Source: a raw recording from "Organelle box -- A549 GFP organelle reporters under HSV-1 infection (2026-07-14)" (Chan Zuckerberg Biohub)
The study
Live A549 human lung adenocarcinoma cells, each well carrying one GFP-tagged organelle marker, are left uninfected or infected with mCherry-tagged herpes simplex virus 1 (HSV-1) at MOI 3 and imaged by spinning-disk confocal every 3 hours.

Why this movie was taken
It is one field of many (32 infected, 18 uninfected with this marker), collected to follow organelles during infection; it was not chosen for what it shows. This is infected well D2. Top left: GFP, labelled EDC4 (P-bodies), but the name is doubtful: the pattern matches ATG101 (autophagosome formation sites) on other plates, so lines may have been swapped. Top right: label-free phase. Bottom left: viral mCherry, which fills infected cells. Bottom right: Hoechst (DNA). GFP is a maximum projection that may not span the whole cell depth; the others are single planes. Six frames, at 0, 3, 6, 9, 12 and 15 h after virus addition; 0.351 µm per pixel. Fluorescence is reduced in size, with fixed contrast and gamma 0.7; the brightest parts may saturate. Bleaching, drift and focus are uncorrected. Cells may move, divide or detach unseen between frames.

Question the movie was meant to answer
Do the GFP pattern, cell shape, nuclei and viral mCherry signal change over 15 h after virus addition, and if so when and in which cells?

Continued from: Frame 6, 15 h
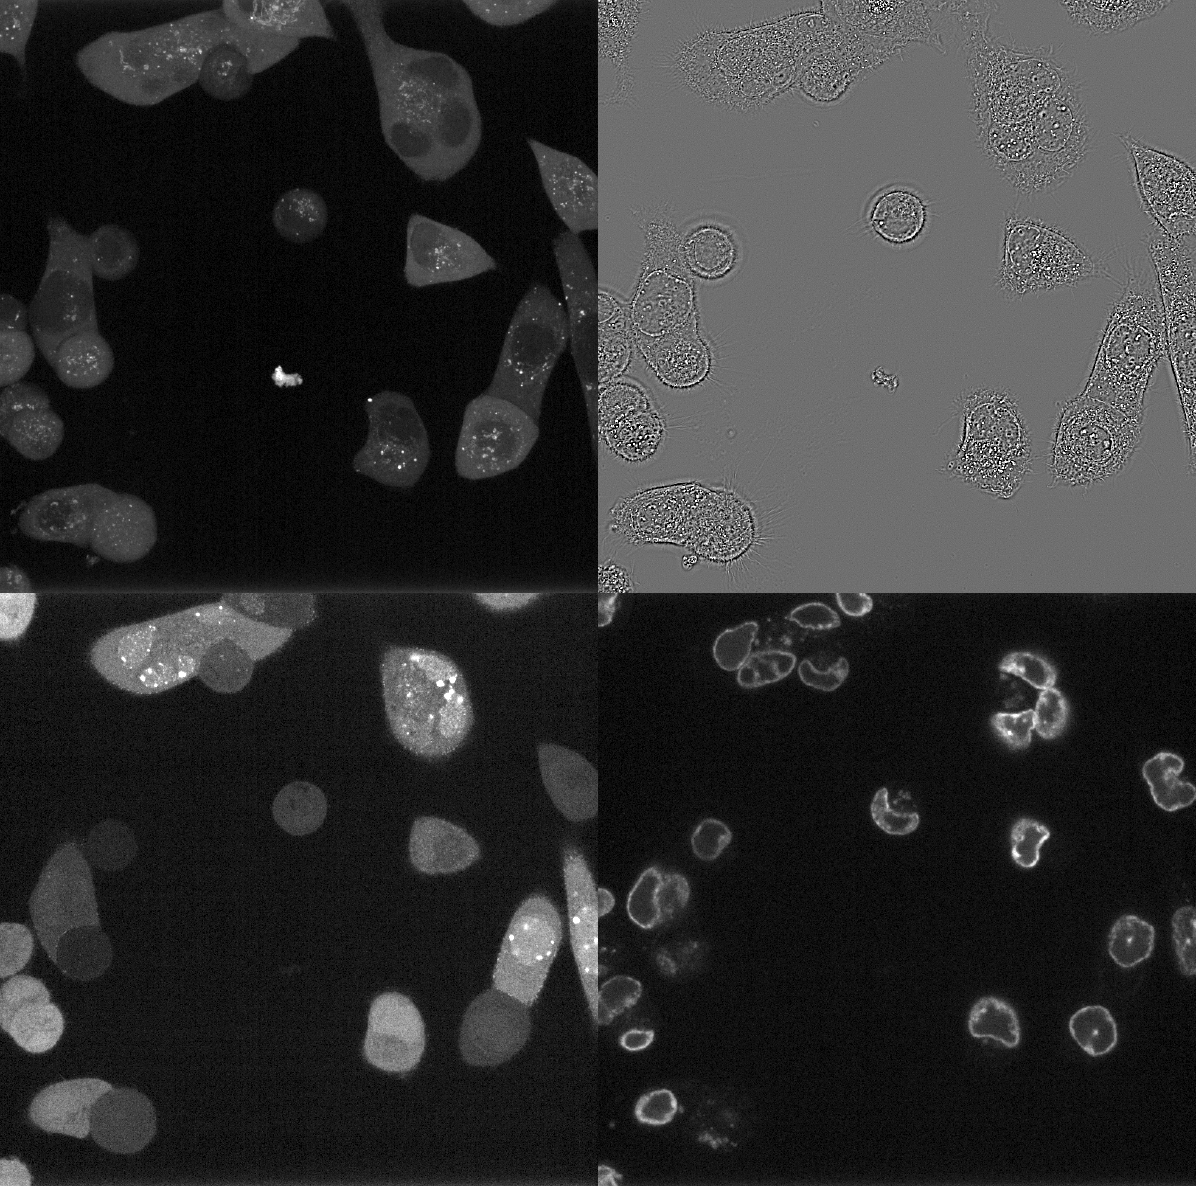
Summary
HSV-1 delivers its DNA to the nucleus, where viral expression and replication reorganise the host genome. At 0 h the A549 cells were spread, with smooth nuclei, abundant GFP puncta and no visible mCherry. By 3 h many had contracted before any reporter appeared, and the area they covered fell from 47% to 22% of the field by 12 h, while uninfected cells spread and divided. mCherry covered about 16% of the cell area at 6 h, 49% at 9 h, 85% at 12 h and 95% at 15 h, at very unequal levels. From 6 h, and widely by 9–15 h, host DNA moved into rims, strands and crescents, consistent with viral compartments displacing chromatin. Some nuclei also gained bright mCherry foci from 6 h, probably replication or assembly sites. Many cells rounded, but some spread again, and strongly positive cells could stay spread. Three upper cells apparently merged by 6 h, and a second group by 12 h; the second brightened abruptly by 15 h. GFP puncta persisted in most cells. No tracked cell clearly died, though a blebbed body with faint DNA was present at the field's edge at 6 h only.

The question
Largely yes. mCherry clearly changes: absent at 0 and 3 h, in a minority at 6 h, nearly general at 12 h, and highest at 15 h, especially in the multinucleated and right-edge cells. Nuclei also clearly change: about 45% are brighter at the rim than the centre at 6 h and about two thirds at 9–15 h, against under a fifth in two uninfected wells. Rims sometimes appear while mCherry is barely detectable. Cells contract from 3 h and many round by 9–12 h. Another field of this well and one of a second infected well contract too, the second well later, and uninfected wells do not, so contraction goes with infection. Shape does not follow mCherry in single cells, so the trigger is open. GFP shows no clear infection-specific change: puncta per cell area fall about as much in uninfected wells. Puncta per nucleus fall roughly threefold, more than in uninfected wells, but rounding can hide puncta. The marker's doubtful identity, bleaching and limited depth prevent a P-body or autophagy conclusion.

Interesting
1. Two multinucleated cells show coordinated infection. Three bordered cells at 3 h became one large upper cell by 6 h, their unequal GFP levels evening out as if cytoplasm had mixed. The joined upper-left cells' nuclei gained foci together by 15 h. Glycoprotein-driven fusion could pool viral products, though wild-type HSV-1 usually fuses cells only to a limited extent (PMC2453120) and multinucleate cells also occur in an uninfected well. Confident of shared cytoplasm in the first, less in the second, and less of the cause; test with a membrane dye, faster imaging and gB-null virus.

2. Chromatin remodelling and nuclear foci are only loosely coupled to reporter brightness. The dim lower-right cell has rimmed DNA with a central spot, while the bright isolated cell lacks obvious foci. In the right-edge cell, grains give way to foci sitting mostly at the nuclear rim. In other HSV-1 infections small replication compartments coalesce as chromatin moves outward (PMC6832731), but rim foci may instead be assembly sites or aggregates. The difference is clear, the cause uncertain; co-stain ICP8 and capsids, and label viral DNA.

3. GFP structures change in single cells. The lower-left cell loses its perinuclear puncta by 9 h, then shows fine puncta by 15 h, as mCherry rises; the top-edge cell's puncta are joined by long threads at 15 h. Structures may disperse and reassemble, or line tubules or fibres, but rounding may also shift the sampled depth. Low confidence in any viral cause; test with full z-stacks and EDC4 and ATG101 antibodies.

